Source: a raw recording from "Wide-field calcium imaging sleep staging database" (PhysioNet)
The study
A collection of GCaMP recordings from 12 mice at 16.81 Hz, in 10 s epochs scored as wake, NREM, REM or artefact; its name indicates use for sleep staging.

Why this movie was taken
It is one recording of many, not chosen for what it shows, so it may be uneventful. The minute was picked to hold a change of state if there was one. Mouse Ms9, live; the authors scored 0-30 s as NREM sleep and 30-60 s as awake, in whole 10 s epochs, so a transition need not fall exactly on a boundary. No stimulus or treatment is mentioned; genotype is not given. Single view of the whole dorsal cortex, front apparently up; single cells are not resolved. Grey shows processed GCaMP (calcium) signal: mid-grey baseline, white +2.2%, black -2.2%; outside the brain is black. The whole-brain mean appears to have been removed, so shared slow waves are hidden and regions can look opposed. 504 frames cover 0-60 s (about 0.12 s apart), each the mean of 2; the file has only about 252 distinct frames. Enlarged 4-fold; one contrast throughout; scale not recorded.

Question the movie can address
Does the spatial pattern or timing of cortical calcium signal differ between epochs scored as different states, and if so where and when?

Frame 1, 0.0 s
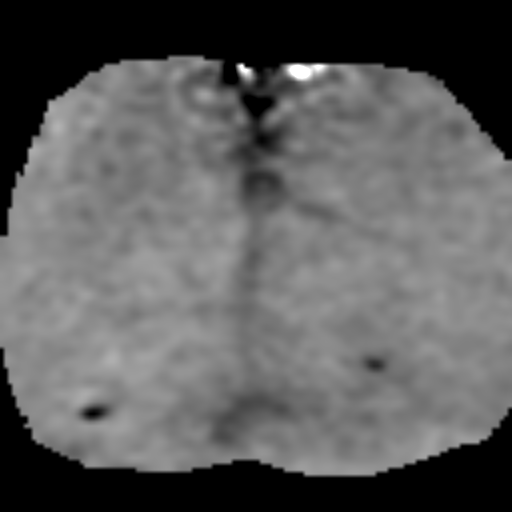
This is the dorsal cortex of a living mouse, both hemispheres seen from above: frontal and motor areas in front, somatosensory areas further back and to the sides, visual areas at the rear, retrosplenial cortex along the posterior midline. GCaMP brightens when calcium enters active cells, so each point pools the activity of many cells, presumably neurons, although the genotype is not given. In other work, NREM cortex alternates between depolarised up states and silent down states, driven by cortical and thalamic loops, and these often travel as slow waves. On waking, cholinergic and noradrenergic input suppresses this alternation, and activity becomes more regional, often tied to movement. The recording asks whether such a change appears near 30 s.

The mouse is scored as in NREM sleep now, but this frame alone cannot confirm it. Most cortex in both hemispheres sits near baseline, with only fine mottling and no area clearly active or silent. A shared up or down state could still be present, because the whole-brain mean appears to have been removed. The strongest signals hug the frontal midline, the midline strip and an oblique branch; these probably reflect the sagittal sinus, its tributaries and skull or window edges rather than neuronal firing. The two small posterior dark spots are also too focal to suggest a cortical area falling silent.

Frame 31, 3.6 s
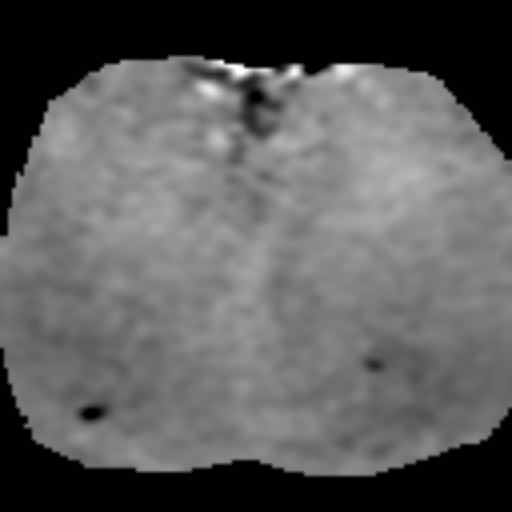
The cortex runs through two front-weighted patterns in its first seconds, both scored as NREM. Right motor cortex leads at 0.4-0.8 s; by 1.1-1.3 s the calcium signal is instead highest in central somatosensory and medial parietal cortex on both sides, about 0.3-0.5% above the cortical mean, and it has largely faded by 2.4 s. From about 3.2 s motor and anterior somatosensory areas lead again, more strongly on the right, while posterolateral cortex, where visual areas lie, falls 0.2-0.3% below the mean at 3.6 s. Brief, bilateral patterns like these would fit NREM slow waves reaching regions at different times, with callosal and thalamic connections keeping the hemispheres together. That is a guess: with the whole-brain mean removed, the posterior cortex may simply be less active than the front, not silent.

The midline strip and oblique branch lose their dark signal within about a second, and at 1.1 s the posterior rim darkens while the anterolateral margins brighten, so slight tissue movement probably contributes. The frontal midline then flips between bright and dark, supporting a vascular or movement origin. The two posterior spots keep their places, so they are probably not neural events.

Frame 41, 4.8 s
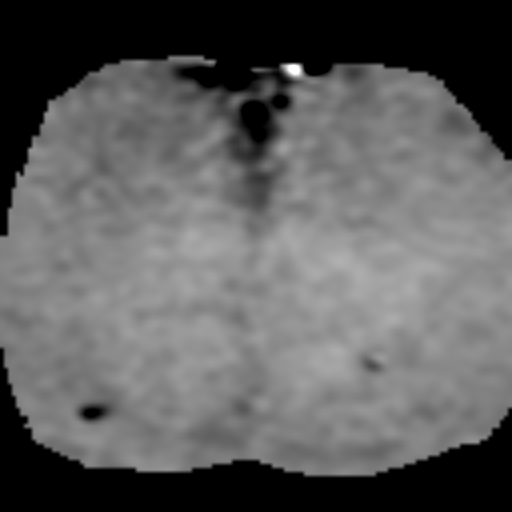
The cortex reverses its front-to-back difference. The motor and anterior somatosensory areas, leading at 3.6 s, lose that lead by about 4.4 s, and at 4.8 s left frontal cortex lies about 0.2% below the mean while central and parietal cortex on both sides lie above it. The higher signal moves backward through neighbouring areas in between: it covers motor and anterior somatosensory cortex at 3.8-3.9 s, central somatosensory cortex by 4.2-4.3 s and right lateral somatosensory cortex by 4.5-4.6 s, always stronger on the right. Posterolateral areas recover from their earlier dip. In human sleep, slow waves travel across the cortex and need the callosum to cross between hemispheres (PMC7363462), and in lightly anaesthetised mice one recurring class spreads from somatosensory and motor cortex to visual cortex (PMC5401891). A slow wave carried by corticocortical and thalamic connections probably fits this order. Still, with the mean removed, a falling front alone could make the back look active.

The low signal at the frontal midline persists, varying in strength and reaching backward along the midline. Blood volume or slight movement around the sagittal sinus remains likelier than silenced medial neurons, but a medial frontal contribution cannot be excluded. The right posterior spot stays in place but weakens towards a bright-dark pair, which suggests slight movement at a vessel or window mark.

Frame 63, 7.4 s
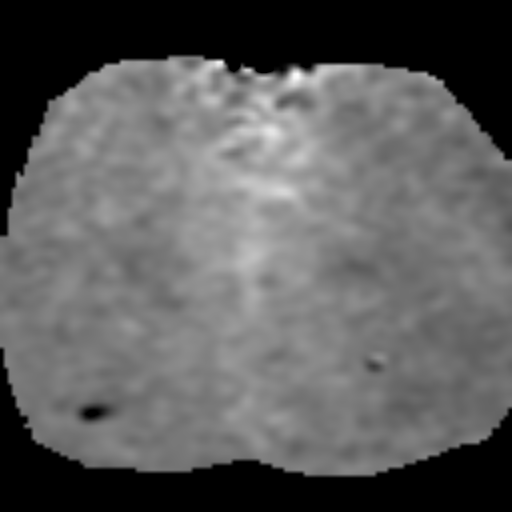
The cortex does not sustain the front-to-back sequence suggested at 4.8 s; its weak activity now alternates between lateral and medial regions. By 5.2 s the central cortex loses its relative lead, and through 5.6 s the highest signal lies in the anterolateral, probably somatosensory, cortex of the right hemisphere, with no equal partner on the left. Signal then rises near the midline at 6.1 s and anterolateral cortex strengthens again by 6.6-6.9 s. At 6.8-7.2 s small matching patches of central somatosensory cortex dip in both hemispheres, by about 0.1-0.2%, and at 7.4 s medial cortex leads while the right lateral cortex dips. Local slow waves, which in other work can involve one region or hemisphere more than another, could produce this, but mean removal makes a medial rise and a lateral fall hard to separate.

The frontal midline goes from strongly low to mottled, then mostly high, with a band reaching backward at 7.4 s that appears within about a tenth of a second. The broader medial rise may include motor or cingulate neurons, but the midline streak could still be blood volume or movement at the sinus. Nothing here indicates waking.

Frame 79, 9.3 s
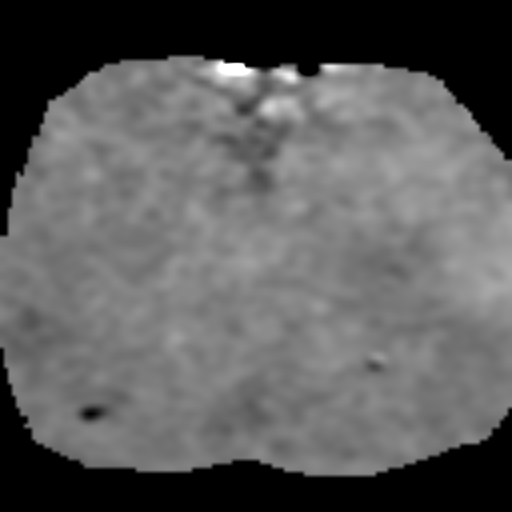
The somatosensory cortex repeats its paired dip, now more strongly. At about 8.3 s, matching patches in both hemispheres, probably trunk, limb or medial barrel cortex, drop about 0.25% below the cortical mean, equally deep on the two sides. The right dip holds through 8.7-9.0 s, broadening and shifting slightly lateral, while the left one weakens; at 9.3 s only a faint right remnant is left. The right anterolateral cortex gains meanwhile, from about 0.1% at 8.3 s to over 0.3% at 9.0-9.3 s.

Paired dips lasting roughly half a second to a second could be local down states, coordinated through callosal and thalamocortical connections, as described for NREM in other work. But with the mean removed, these areas may only be joining a shared rise less, and uncorrected blood volume could also contribute.

The medial rise of 7.4 s became diffuse by 7.6-8.0 s and faded. At 8.5 s a bright streak ran along the whole midline and was gone within about 0.1 s. So fast and so tightly tied to the sagittal sinus, it still suggests a vascular, movement or mean-removal effect rather than medial neurons. Nothing here indicates waking.

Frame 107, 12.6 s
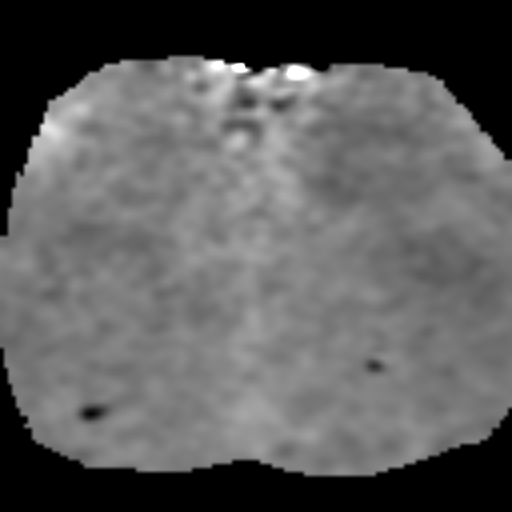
The anterior cortex takes the lead on both sides, then passes it on. From 9.4 to 10.0 s motor and anterolateral areas rise together, to about 0.4% on the right and 0.2% on the left, while posterolateral cortex lies below the mean; on the right the signal forms an oblique band through probable mouth, forelimb or whisker cortex. By 10.1-10.5 s the higher signal is central and medial, and the front is low. The right anterolateral cortex returns, largely alone, by 11.0 s and stays high to about 11.7 s, then fades. By 12.6 s the right frontal cortex lies below baseline, while a small patch brightens at the left anterolateral edge. A bilateral pulse moving centrally, then a one-sided one, would fit NREM slow waves that recruit the hemispheres unequally, but two cycles do not establish a rhythm.

During the second pulse, from 11.1 to 11.7 s, somatosensory cortex dips 0.2-0.3% on both sides and the midline rises along most of its length, staying slightly high to 12.6 s. Medial cingulate and retrosplenial neurons may contribute, but mean removal and blood volume in the sinus could produce the same opposition. The left patch touches the brain margin, so slight movement could explain it. Waking is not evident.

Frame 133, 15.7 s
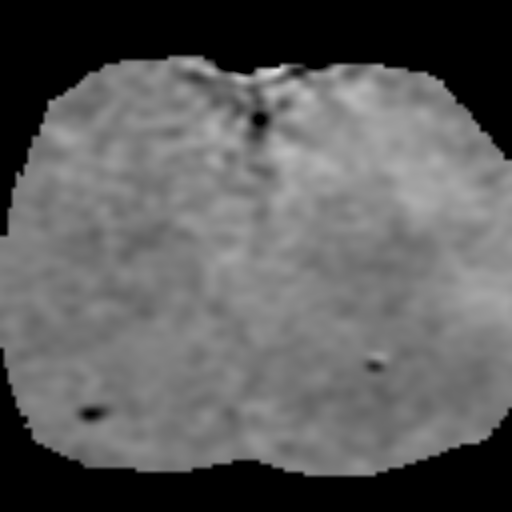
The right anterolateral cortex, probably somatosensory with adjoining motor areas, becomes relatively active twice more. It is still low at 13.1 s, then rises by 13.7-14.2 s, with a weaker partner on the left, while the right lateral cortex just behind it, probably barrel cortex, dips. By 14.7-15.3 s the higher signal lies in central and medial parietal cortex and the frontal lead is gone. At 15.7 s the right anterolateral cortex leads again, now with a patch at the lateral margin, and the right posterior cortex is slightly low.

The front-then-centre order resembles the shift at 3.6-4.8 s, so an NREM slow wave spreading through corticocortical connections remains plausible. Successive regional rises, or mean removal, could mimic spread. The repeated right-sided lead suggests a locally excitable region, or uneven optics or blood volume.

The frontal midline switches from a bright streak at 13.1 s to a compact low spot that shifts position, favouring sinus or movement effects. The left edge patch was gone by 13.1 s. Waking is not evident.

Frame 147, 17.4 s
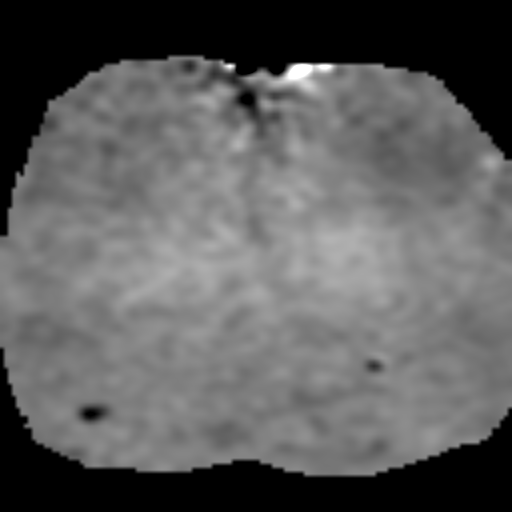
The cortex repeats the front-then-centre sequence, now most clearly and in both hemispheres. The right anterolateral and motor cortex stays relatively active from 15.7 to 16.9 s, with a weaker left partner, while parietal cortex and perhaps medial barrel cortex behind it dip at 16.0 s and right visual cortex dips at 16.2-16.3 s. At 16.8 s the lead includes medial frontal cortex and the midline. By 17.2 s it has passed to paired central patches, probably limb and trunk somatosensory cortex, and at 17.4 s these form a broad band, about 0.4% above the mean, while anterolateral cortex falls low on both sides, more deeply on the right.

This reversal within about half a second fits an NREM slow wave: anterior neurons may be entering a down state while central neurons are still depolarised, with callosal and thalamic links pairing the sides. The recurrence makes chance noise less likely, but mean removal still hides whether the centre rose or the front merely fell. The frontal rim and sinus keep flickering independently of this pattern, and waking is not evident.

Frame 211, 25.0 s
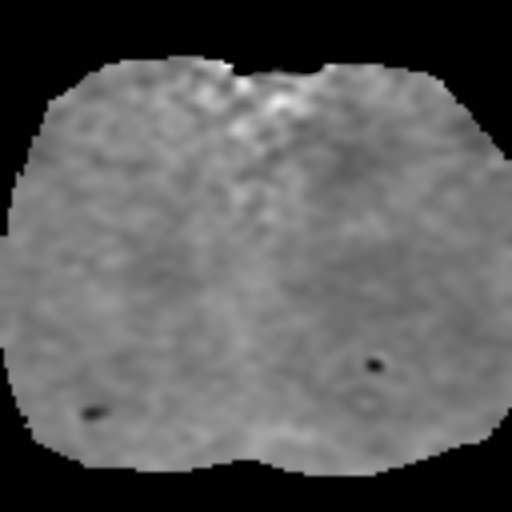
The front of the cortex now stays relatively low for several seconds while higher signal moves through the areas behind it. The paired central patches fade by 18.2 s. From 19.2 s central somatosensory cortex rises again on both sides; by 19.6-19.8 s the rise reaches lateral areas, by 20.1 s right posterolateral cortex, and from 20.7 to 21.4 s it is strongest in left lateral cortex, probably barrel or auditory, with a weaker right partner. Further right-sided central rises follow at 22.1-22.6 and 23.0-23.8 s. Motor and anterolateral cortex, apart from a short partial recovery near 19.3 s, average 0.1-0.2% below the mean throughout. By 25.0 s medial posterior cortex, probably retrosplenial and medial visual, is slightly high, and right somatosensory and frontal areas are low.

The shift backward and sideways in about a second and a half could be an NREM slow wave passing beyond central cortex. The anterior low is different: down states usually last hundreds of milliseconds, so about seven seconds suggests a slower regional change, such as infraslow drift or blood volume, with waves riding on it, and mean removal exaggerates the opposition. The frontal midline is strongly low at 19.8-20.5 s and later switches sign, favouring sinus or movement effects. Nothing clearly indicates waking.

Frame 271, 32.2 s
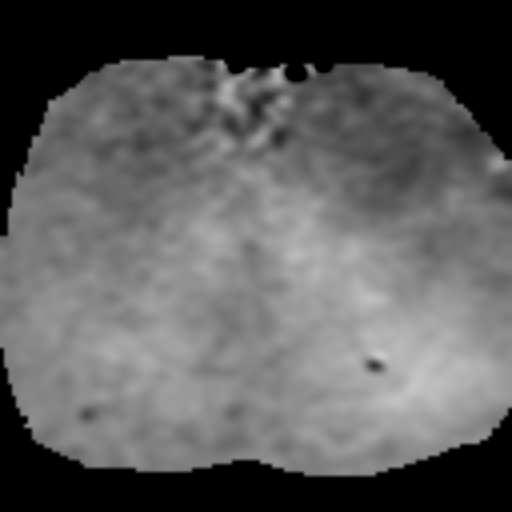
The cortex swings between anterior and posterior leads as the scored boundary passes, ending in its strongest contrast so far. At 26.1-26.8 s right motor and anterolateral areas rise steeply, to about 0.7%, with a weaker left partner. The lead passes to medial frontal and central cortex by 26.9-27.4 s while right anterolateral cortex falls low, and the right front stays low to 28.5 s. After weaker contrast, motor and anterolateral cortex lead again on both sides at 30.1-30.4 s, briefly and with a familiar pattern. Then frontal areas sink from about 32.0 s, and by 32.2 s frontal and anterolateral cortex is 0.6-0.7% below the mean on both sides while parietal and visual cortex is high.

This last reversal extends further back than the one at 17.4 s, and its posterior part appears within about 0.1 s, across the whole field, where earlier shifts took half a second or more. It could be a large slow wave outlasting scored NREM, a regional shift during arousal, or partly movement. Movement-related activation would more likely raise motor cortex, but mean removal and blood volume make that weak evidence. A bright-dark pair at the right lateral margin and stronger frontal-rim disturbance hint at slight movement.

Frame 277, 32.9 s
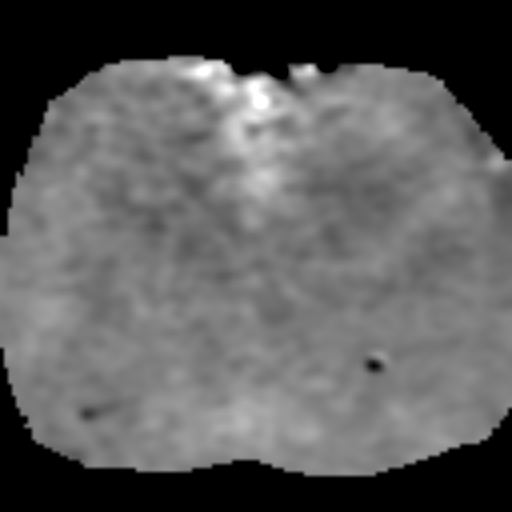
The cortex loses most of its front-to-back contrast within about 0.7 s, and the low zone moves backward as it does. The right posterolateral cortex loses its lead first, falling from 0.6% to near the mean by 32.4 s, while right central and parietal cortex holds on to about 32.7 s. Frontal and anterolateral areas stay low to 32.6 s. The most anterior right cortex then recovers, turning slightly high at 32.8 s, so the remaining low zone lies further back, in probable motor and limb somatosensory cortex. By 32.9 s that dip is weak, and retrosplenial and medial visual cortex is slightly high.

Anterior neurons may be leaving a down state as more posterior ones enter theirs, which would suit a slow wave persisting past the scored boundary. The posterior collapse within about 0.2 s is quick for GCaMP, though, so movement or mean removal could mimic part of this.

The frontal midline turns from mottled to mostly high and extends backward. Medial motor or cingulate neurons could be activating, perhaps with arousal, but blood volume or movement at the sinus is likelier beside such a grainy, rapidly changing rim.

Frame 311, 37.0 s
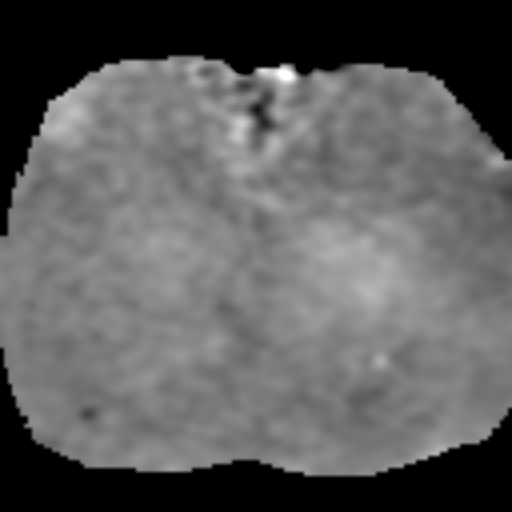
The medial frontal region rises to its highest signal of the recording so far and stays there for about three seconds. It averages about 1.1% from 32.7 to 36 s, peaks near 1.5% around 33.8 s, and then turns mottled and partly low by 37.0 s. Meanwhile the dip in motor and limb somatosensory cortex deepens on both sides to 33.2-33.8 s as retrosplenial and medial visual cortex rises. By 34.2-35.7 s the low zone remains mainly in right lateral, probably barrel, cortex, with a weaker left partner; central cortex then gains, and by 37.0 s paired somatosensory patches lead, stronger on the right.

The low zone moving backward and laterally could be a late slow wave, since quiet wakefulness can also carry them (PMC5401891). The sustained midline rise needs another cause. Cingulate and medial motor neurons may join arousal, but cerebral blood volume is larger in NREM than awake (PMC7758068), so a fall on waking could reduce absorption over the sinus and brighten it if that was not corrected.

The right posterior spot flips from dark to bright between 34.1 and 34.4 s. So abrupt a step suggests slight tissue movement more than vessel constriction or firing, and its timing fits arousal without proving it.

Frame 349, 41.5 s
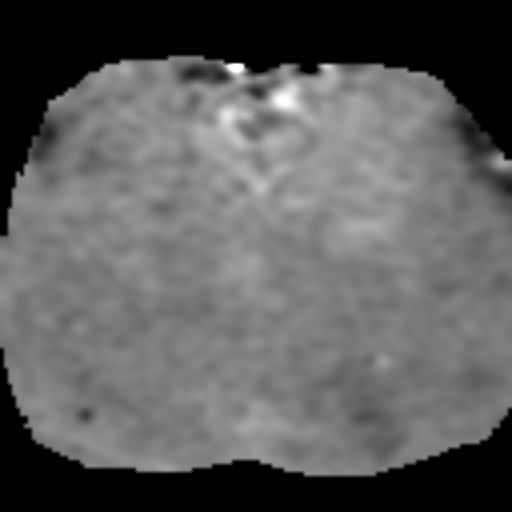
The cortex shows one more bilateral front-to-back contrast before a lull. The paired somatosensory lead is lost within about 0.7 s, and the same areas are slightly low on both sides by 38.5 s, more clearly on the left. Right anterolateral to lateral cortex, probably including barrel areas, is low from 39.2 to 40.8 s. At 40.1-40.5 s motor and frontal cortex rises on both sides, about 0.25%, while posterolateral cortex is low by a similar amount. By 41.5 s contrast is weak again, with a small medial and right frontal to central rise. Anterior leads of this kind also occurred in scored NREM, so slow regional activity continues in the epoch scored as awake, although mean removal could produce the posterior dip. The lull is no better a sign of arousal, since similar lulls occurred in NREM.

The left anterolateral margin, bright on and off since about 36.7 s, darkens briefly at 40.4-40.5 s, brightens strongly by 40.8 s and turns dark by 41.5 s; the right margin is also dark beside a bright spot. Brief bright margins appeared in NREM too, at 12.6 s, but paired dark ones did not. Head or tissue movement, or a blood-volume shift, is likelier than neuronal firing. Movement would fit waking but does not prove it.

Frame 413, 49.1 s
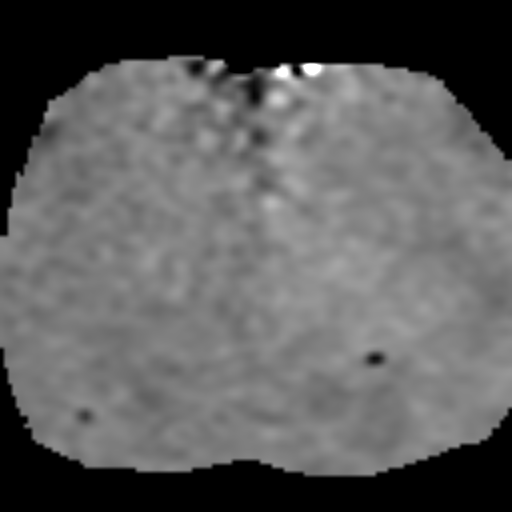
The cortex keeps producing regional contrasts in scored waking, including another front-then-centre passage. Right central somatosensory cortex leads to about 43.7 s. At 45.8-46.6 s motor and anterior somatosensory cortex rises on both sides, by about 0.15-0.3%, while posterior cortex is low. At 48.0-48.7 s anterior areas lead, mainly on the right, and by 48.9 s the lead lies in central somatosensory cortex on both sides, near 0.5% on the right; at 49.1 s only a weak right remnant is left. Slow waves can occur in quiet wakefulness (PMC5401891), so this need not contradict the score.

The clearest fast event comes at 44.2-44.4 s, when the whole sagittal sinus, its tributaries and the posterior confluence go strongly low for two or three tenths of a second while cortex on both sides is high. This resembles the first second of the movie. Vessels hold little GCaMP, so a large shared cortical rise, subtracted from every point, could leave them dark; movement or blood volume could do the same.

The right posterior spot darkens from then, mostly by 46.3 s, when the posterior rim also darkens for a moment, and the dark right margin fades. A small tissue shift or blood-volume change, possibly with movement, is likelier than firing.

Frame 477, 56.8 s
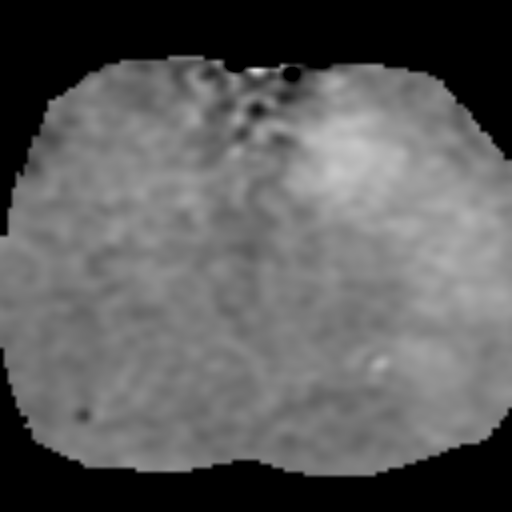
The anterior cortex again leads on both sides and hands over to the centre. First, by 51.7 s, the midline is high from medial frontal to retrosplenial cortex while left lateral cortex is low; cingulate and retrosplenial neurons may be active together, but blood volume in the sinus could add to the streak. From 52.9 s motor and anterolateral cortex rises, almost equally at first, reaching about 0.4% on the right and 0.3% on the left at 53.7 s, with left posterolateral cortex low. By 54.5 s the lead includes central somatosensory cortex, mainly right, and the frontal midline is low. A second right-sided pulse follows at 54.9-55.4 s. An oblique right anterolateral band appears by 56.4 s, and at 56.8 s a strong patch covers probable right motor and forelimb cortex, with a weaker rise in lateral somatosensory cortex and no equal left partner.

The bilateral sequence resembles those in scored NREM, so it does not mark sleep by itself. One-sided sensorimotor activation would fit waking movement of the opposite limb or whiskers, but no behaviour is shown, and the right side also led during NREM. The right posterior spot turns from dark to mixed by 53.0 s and bright from about 54 s, so a small tissue shift or blood-volume change may contribute.

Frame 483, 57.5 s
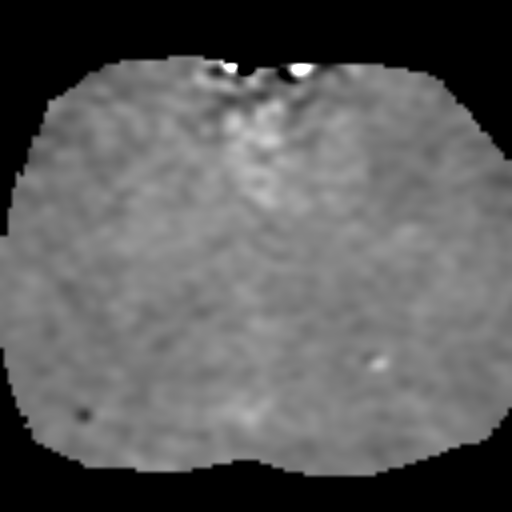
The right motor and forelimb cortex loses its one-sided lead almost at once. The patch, about 0.75% above the mean at 56.8 s, is down to about 0.5% and less sharply bounded at 56.9 s and has gone by 57.0 s. By 57.1 s right anterolateral cortex is slightly low, and most of both hemispheres stays near baseline. A brief sensorimotor burst could end like this, but a fall over about a quarter of a second is near the limit for GCaMP, from which calcium usually unbinds over at least one to a few hundred milliseconds. Mean removal or movement may have sharpened it. A blood-volume change would usually be slower and is less likely for the patch.

By 57.5 s the medial frontal cortex is relatively high, with a faint retrosplenial rise. Cingulate and retrosplenial neurons may be co-active, but the frontal rim flickers from frame to frame, so movement at the sinus remains possible. No slow wave or lasting waking pattern can be identified.

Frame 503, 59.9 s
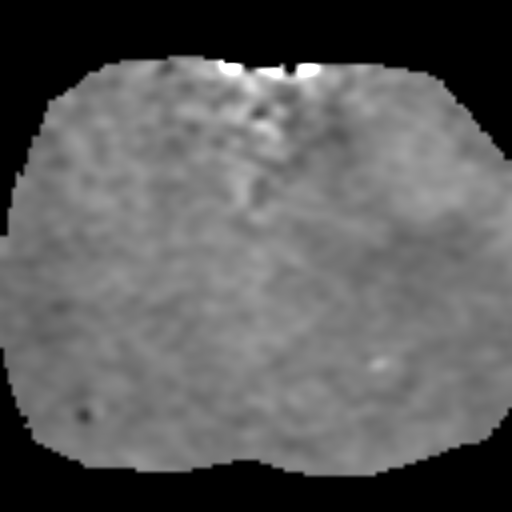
The cortex ends the minute with weak, brief and mostly right-sided contrasts. Right lateral, probably barrel, cortex is slightly high at 57.9-58.3 s while the somatosensory cortex medial to it dips. A small right motor patch follows at 58.6-58.7 s and is gone by 59.0 s. From 59.4 s right anterolateral cortex tends to lead while the somatosensory cortex behind it, probably limb or medial barrel areas, is low; at 59.5 s the midline is faintly high back to retrosplenial cortex.

An anterolateral lead over a dip just behind it also appeared at 13.7-14.2 s in scored NREM, so local networks probably produce it in both states, and it cannot mark waking. Medial frontal signal stays mostly high, but its grain keeps rearranging, so sinus movement may mask any cingulate activity.

Across the minute, no pattern switches at 30 s and then lasts. The nearest thing to a transition is a cluster two to six seconds later: the strongest reversal, a sustained medial frontal rise and the posterior spot's step, all probably tied to arousal or movement rather than to a new cortical pattern. Mean removal may hide the global slow waves that would best separate the states.

